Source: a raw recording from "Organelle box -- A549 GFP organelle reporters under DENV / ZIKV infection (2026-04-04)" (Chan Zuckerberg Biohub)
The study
Live A549 human lung adenocarcinoma cells, each well carrying one GFP-tagged organelle marker, were imaged in 3D every 6 hours on a spinning-disk confocal, either uninfected or infected with Dengue or Zika virus. The GOLGA2 line has two sets of wells, with 18 fields per condition.

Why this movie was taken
It is one uninfected control field (well B4), for comparison with the infected wells; nobody chose it for what it shows. Left: GFP-GOLGA2, a Golgi apparatus marker, as the archive's maximum projection, which may not span the whole cell depth; it is reduced in size and shown with gamma 0.7 and fixed contrast, and the brightest parts can saturate. Right: label-free phase of the same field, one plane, reconstructed from brightfield. Scale 0.352 µm per pixel. There are five frames, at 0, 6, 12, 18 and 24 h after the first; in infected wells, filming began a few hours after virus was added. Cells can move, divide or detach unseen between frames. Bleaching, drift and focus are uncorrected. The predicted nucleus and membrane channels are not shown. Fields of one well may overlap and are not independent replicates.

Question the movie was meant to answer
Without virus, what do the GOLGA2 signal, cell shape and cell number do over 24 h, and does anything change?

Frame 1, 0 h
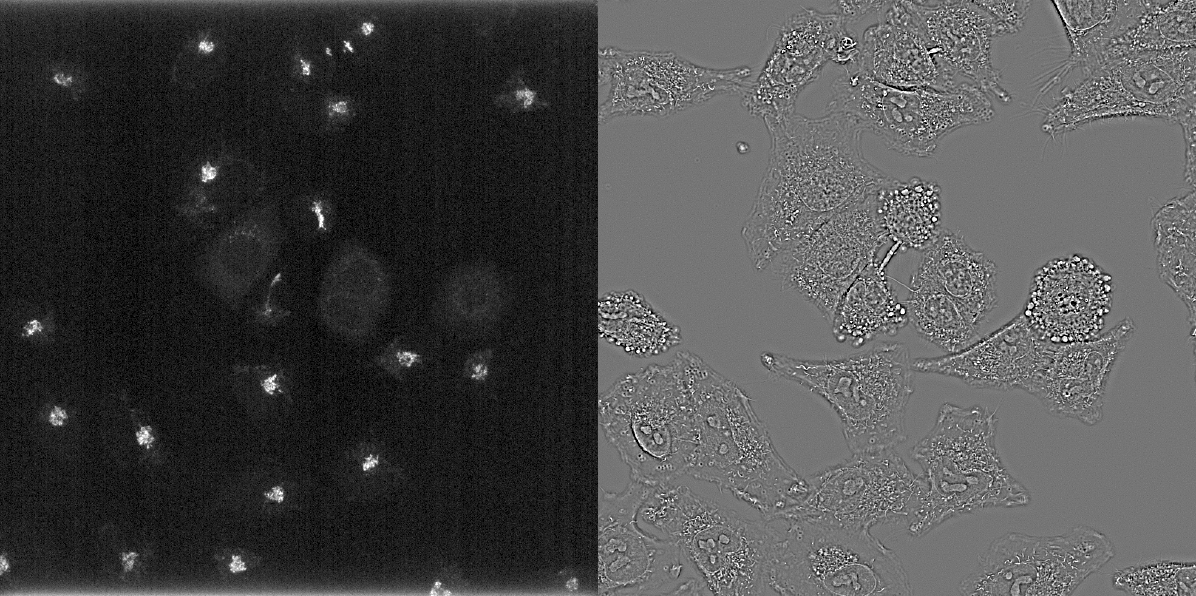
GOLGA2 (GM130) is a coiled-coil protein on the cis face of the Golgi, where it helps tether vesicles arriving from the ER and link stacks into a ribbon. In interphase cells, dynein carries Golgi membranes along microtubules toward the centrosome (PMC8834581), so the ribbon sits beside the nucleus. At mitosis, work in other cells shows that CDK1 phosphorylates GM130 and the Golgi breaks up (PMC6754406), to be rebuilt in the daughters. Flaviviruses bud into the ER and mature through the Golgi, so this uninfected field shows how much Golgi change A549 cells make by themselves.

At the start the Golgi is mostly intact: most cells hold one compact, lobed GOLGA2 cluster near the nucleus. The cells are subconfluent, spread and angular, with open substrate over about a third of the field.

Some cells are probably finishing division. Near the top, a short bridge joins two cells, each with a main GOLGA2 cluster and a second piece facing the bridge, the paired arrangement reported in late cytokinesis (PMC5879097). Two compact granular cells joined by a strand have elongated Golgi and may also be daughters.

A few cells have only diffuse GOLGA2. One is rounded and granular, but its signal still dips over a nucleus, so mitotic disassembly is not well supported; poor attachment, dying or weak expression are possible. The others are flatter: one with scattered puncta, and a patch holding two nuclei.

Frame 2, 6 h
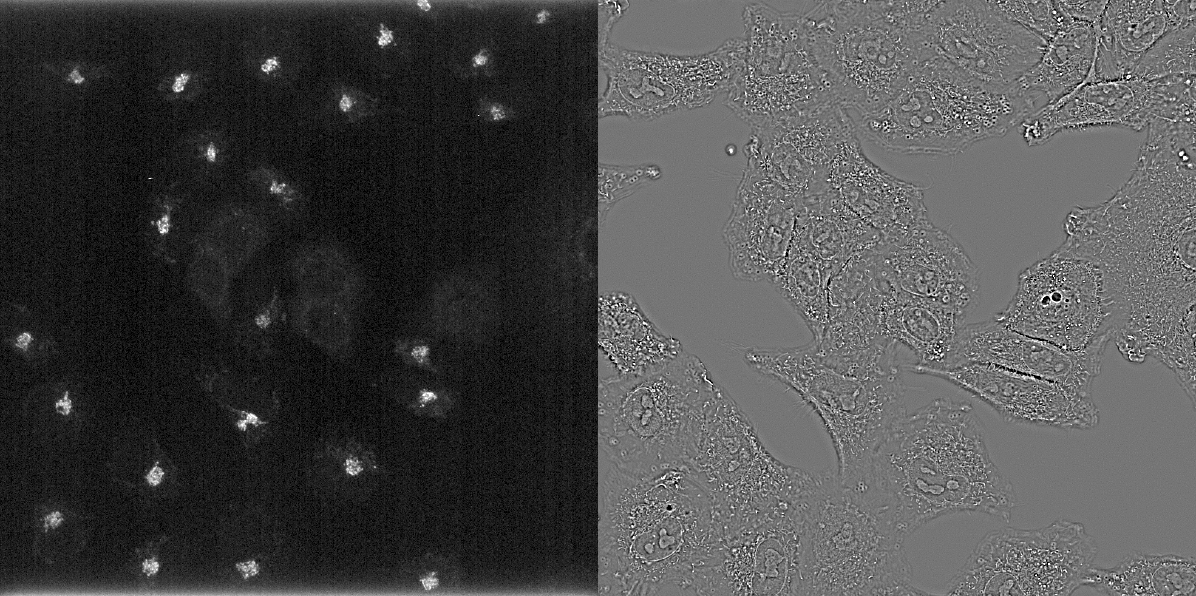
The population is spreading and dividing while its Golgi stays compact. In the upper left of the central sheet, the cell with puncta in diffuse GOLGA2 had one large nucleus, and its place now holds two smaller nuclei, both surrounded by diffuse signal. The broad cell above it, which had one bright Golgi, seems replaced by two cells with one each. Both probably divided unseen, though crowding makes identities uncertain. The two cells joined by a strand have flattened into the same sheet, and their elongated GOLGA2 has become compact clusters, the lower one dimmer with a faint tail. This supports the daughter reading, with microtubules probably drawing Golgi membrane back toward each centrosome.

The large rounded cell has apparently also flattened and now holds a pair of dark vacuole-like bodies, yet its position still carries only diffuse GOLGA2. Reassembly usually takes well under 6 h, so mitosis does not explain it. The central diffuse patch keeps the two nuclei it began with, so it shows no division. Weak expression, mislocalised tag or autofluorescence probably explains this subset better than Golgi breakdown.

Elsewhere, cells spread and change shape, and open substrate falls from about a third to a quarter of the field; two neighbours now lie tightly side by side, but their Golgi stays compact. Uninfected cells thus remodel substantially without widespread Golgi dispersal.

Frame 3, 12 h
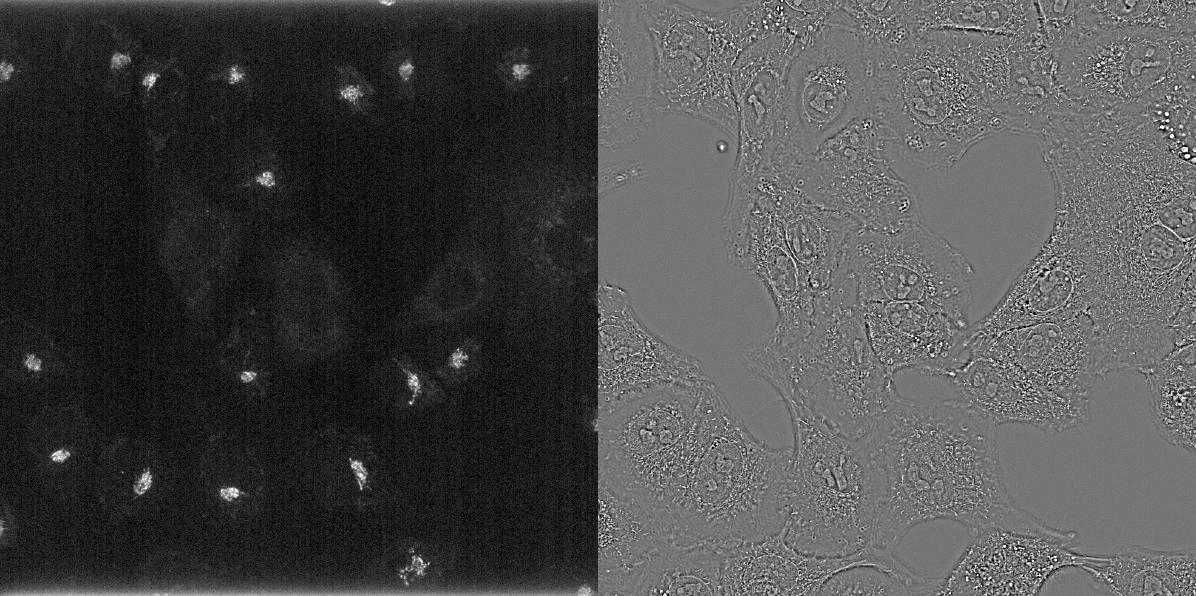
The system is mostly moving and reconnecting, and the Golgi is carried along rather than taken apart. Cells reach across open substrate, so the central sheet now joins its right-hand neighbours more broadly. The lower cell that had a branched GOLGA2 cluster has probably moved downward, and its Golgi is now compact beside its nucleus, consistent with continued dynein-driven gathering.

Golgi shape varies: the large spread cell has an elongated cluster, as does one of the paired neighbours. In the granular, contracted-looking cell near the bottom, GOLGA2 has loosened into pieces. This could be ribbon unlinking before mitosis or just remodelling during movement; the cell has not rounded up.

Cells with diffuse GOLGA2 persist, so this state is stable for hours without virus. Phase shows two nuclei in each of the two central patches, separated by a distinct cell border in one; the left pair lie close together and could be two daughters or one binucleate cell. The formerly rounded cell is now spread, with one nucleus and a faint GOLGA2 rim around it, so it did not divide into two. A very large cell that has come into view at the right has two abutting nuclei, with only scattered puncta around them. Slightly fewer compact Golgi are visible, but cells cross the field edges, so this is not evidence of death.

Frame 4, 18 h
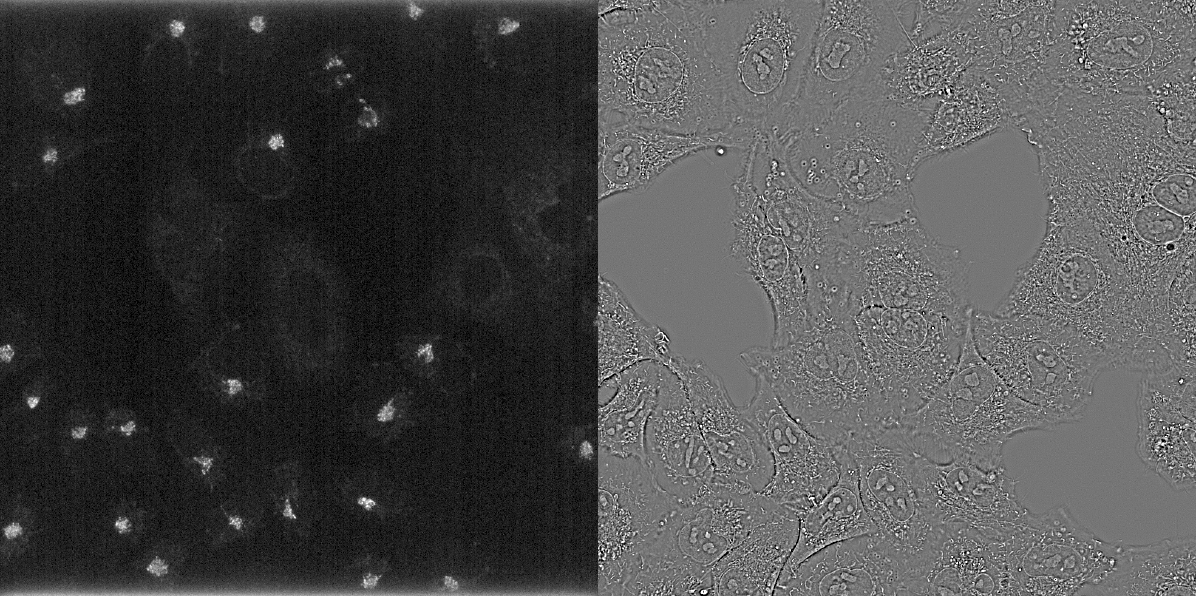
The population has probably gone through a burst of division. In the lower left, four broad cells have given way to about twice as many smaller, tightly bordered ones, each with its own compact GOLGA2 cluster. A typical cluster there carries between half and two thirds of its earlier signal, while the summed signal is not reduced. That is expected when the ribbon is partitioned and rebuilt around two centrosomes. No mitosis was caught and some cells may have entered from outside, so the exact number of divisions is unknown.

Near the top, two small granular cells, apparently still joined by a short bridge, now lie where one broad cell was. Their GOLGA2 is in separate pieces, probably still reassembling after division. At the bottom, where the Golgi had loosened, there are now two compact clusters in flattened cells. This would fit a division, but a neighbour may have moved in, so the premitotic reading remains unproven.

The cells with diffuse GOLGA2 have not regained a ribbon, and their signal is fainter than at the start, through spreading, dilution or bleaching. Their lasting state sets them apart from neighbours that rebuild Golgi and supports a stable expression or targeting difference. The large binucleate cell at the right keeps its scattered puncta and now has one or two round dark droplets beside its nuclei.

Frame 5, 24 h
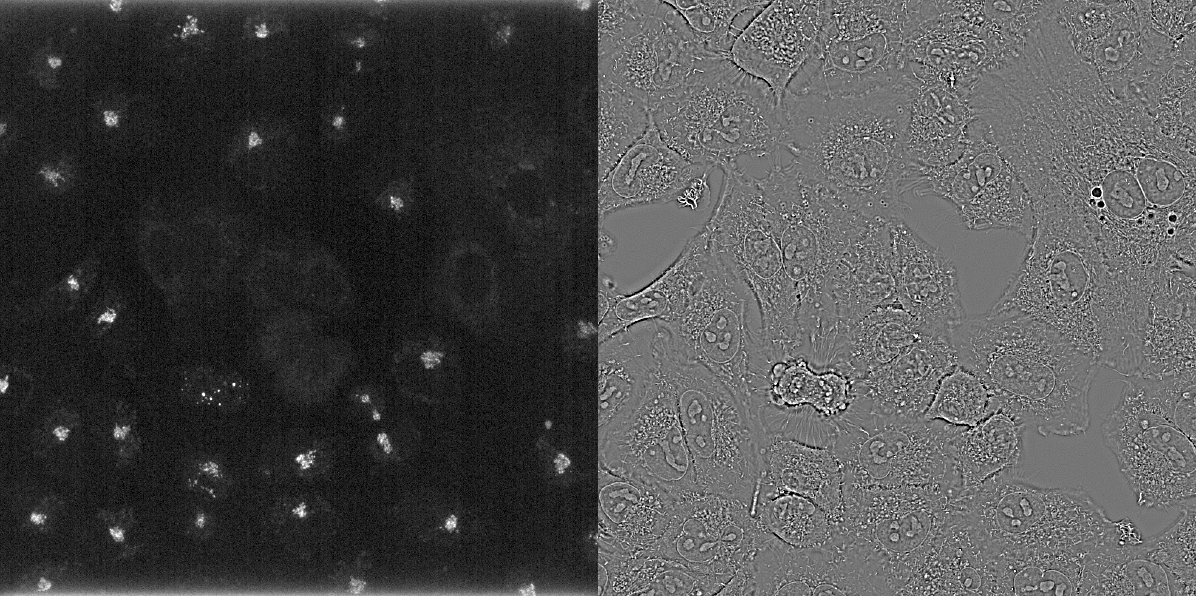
The population is still dividing, and one cell is now caught in the act. Left of centre, a contracted, dumbbell-shaped cell with retraction fibres is apparently in cytokinesis, and its GOLGA2 is scattered as bright puncta through a faint haze. This directly links Golgi dispersal to division without virus; in other cells the ribbon is unlinked in G2 and then disassembled after CDK1 phosphorylates golgins (PMC9263219).

Just below, two small, tightly bordered cells have looser or smaller GOLGA2 clusters, and in another compact pair to the right the upper Golgi is in two pieces and the lower elongated, all strung toward the shared border. Both pairs are probably recent daughters. The pair near the top has spread and its main clusters are compact, though a bridge remains and one cell keeps a separate Golgi piece beside it. A contracted cell at the upper edge has fragmented GOLGA2, perhaps before or after mitosis.

Cells with diffuse GOLGA2 have also multiplied. The central patch, which held two nuclei, now holds about four, probably because both cells divided, and all their surroundings still show only diffuse signal. Division thus did not restore a ribbon, so the state seems to be inherited. The large binucleate cell at right has gained more round droplets, possibly lipid or vacuoles. Open substrate has shrunk to about 4% of the field, while Golgi breakdown is local, apart from this stable diffuse subset.

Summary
GOLGA2 marks the cis-Golgi. In interphase, microtubules and dynein gather these membranes beside the nucleus; in other cells, mitotic phosphorylation of GOLGA2 helps disperse them so that daughters can inherit and rebuild them.

At 0 h, most cells hold one compact Golgi in a sparse sheet, and a bridged pair near the top and a strand-linked pair look like daughters. By 6 h, the strand-linked pair has flattened with compact Golgi, and two other cells of the central sheet, one of them diffuse, have probably divided. By 12 h, cells have spread and connected across open substrate, while one contracted bottom cell has a loosened Golgi. At 18 h, the lower left holds smaller, more numerous cells, probably after division, each with a smaller share of Golgi. At 24 h, a dumbbell-shaped cell, apparently in cytokinesis, has scattered GOLGA2 puncta, and other pairs look like recent daughters. The sheet is then nearly closed. A few cells show only diffuse or faintly punctate GOLGA2 throughout, and keep this state even when they seem to divide.

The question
The movie answers this partly. GOLGA2 stays mainly compact and juxtanuclear in every frame; dispersal is local and often fits division, most directly at 24 h. Cells spread, bridge gaps and become smaller and more crowded; open substrate falls steadily from about 34% to 4% of the field. Bright Golgi clusters number about 25 at 0 h, dip to about 22 at 12 h and reach 35 to 40 at 24 h, some of them fragments of one Golgi. This suggests growth, but migration across field edges and cells without clusters prevent a true cell count. The signal in a typical cluster falls by about 30% over the day, as expected if Golgi is shared among more cells, although uncorrected bleaching could contribute. Two other control fields also fill in and gain clusters; typical cluster signal falls in one but not in the other. Controls therefore change over time, so infected wells need time-matched comparison, across many fields.

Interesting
1. Some cells keep diffuse GOLGA2 at every time point. The left patch goes from one nucleus to two by 6 h, and the central patch from two to about four by 24 h, without a ribbon appearing. This looks like a heritable low-expression or mistargeted state, and similar cells occur in other uninfected fields. Persistence is fairly certain and inheritance likely; the cause is not known. Staining endogenous GM130 and a second Golgi protein, alongside an untagged control for autofluorescence, would separate tag failure from real Golgi loss.

2. The large cell at right appears binucleate from 12 h, when it comes into view, with faint scattered GOLGA2 and droplets that increase from 18 to 24 h. Failed cytokinesis, fusion or overlap could explain it; the two nuclei are clear, the cause is not. Membrane, DNA, centrosome and neutral-lipid stains, with earlier tracking, would test this.

3. Several probable daughter pairs have Golgi pointing toward, or a separate piece beside, their shared bridge or border: two at 0 h (strand-linked, and bridged near the top) and two at 24 h (right of centre, and near the top). In other cells, each daughter reforms one Golgi element near the midbody and one near the centrosome during cytokinesis (PMC5879097), which fits. Confidence is moderate with four pairs; imaging every few minutes with centrosome and midbody markers would test it.

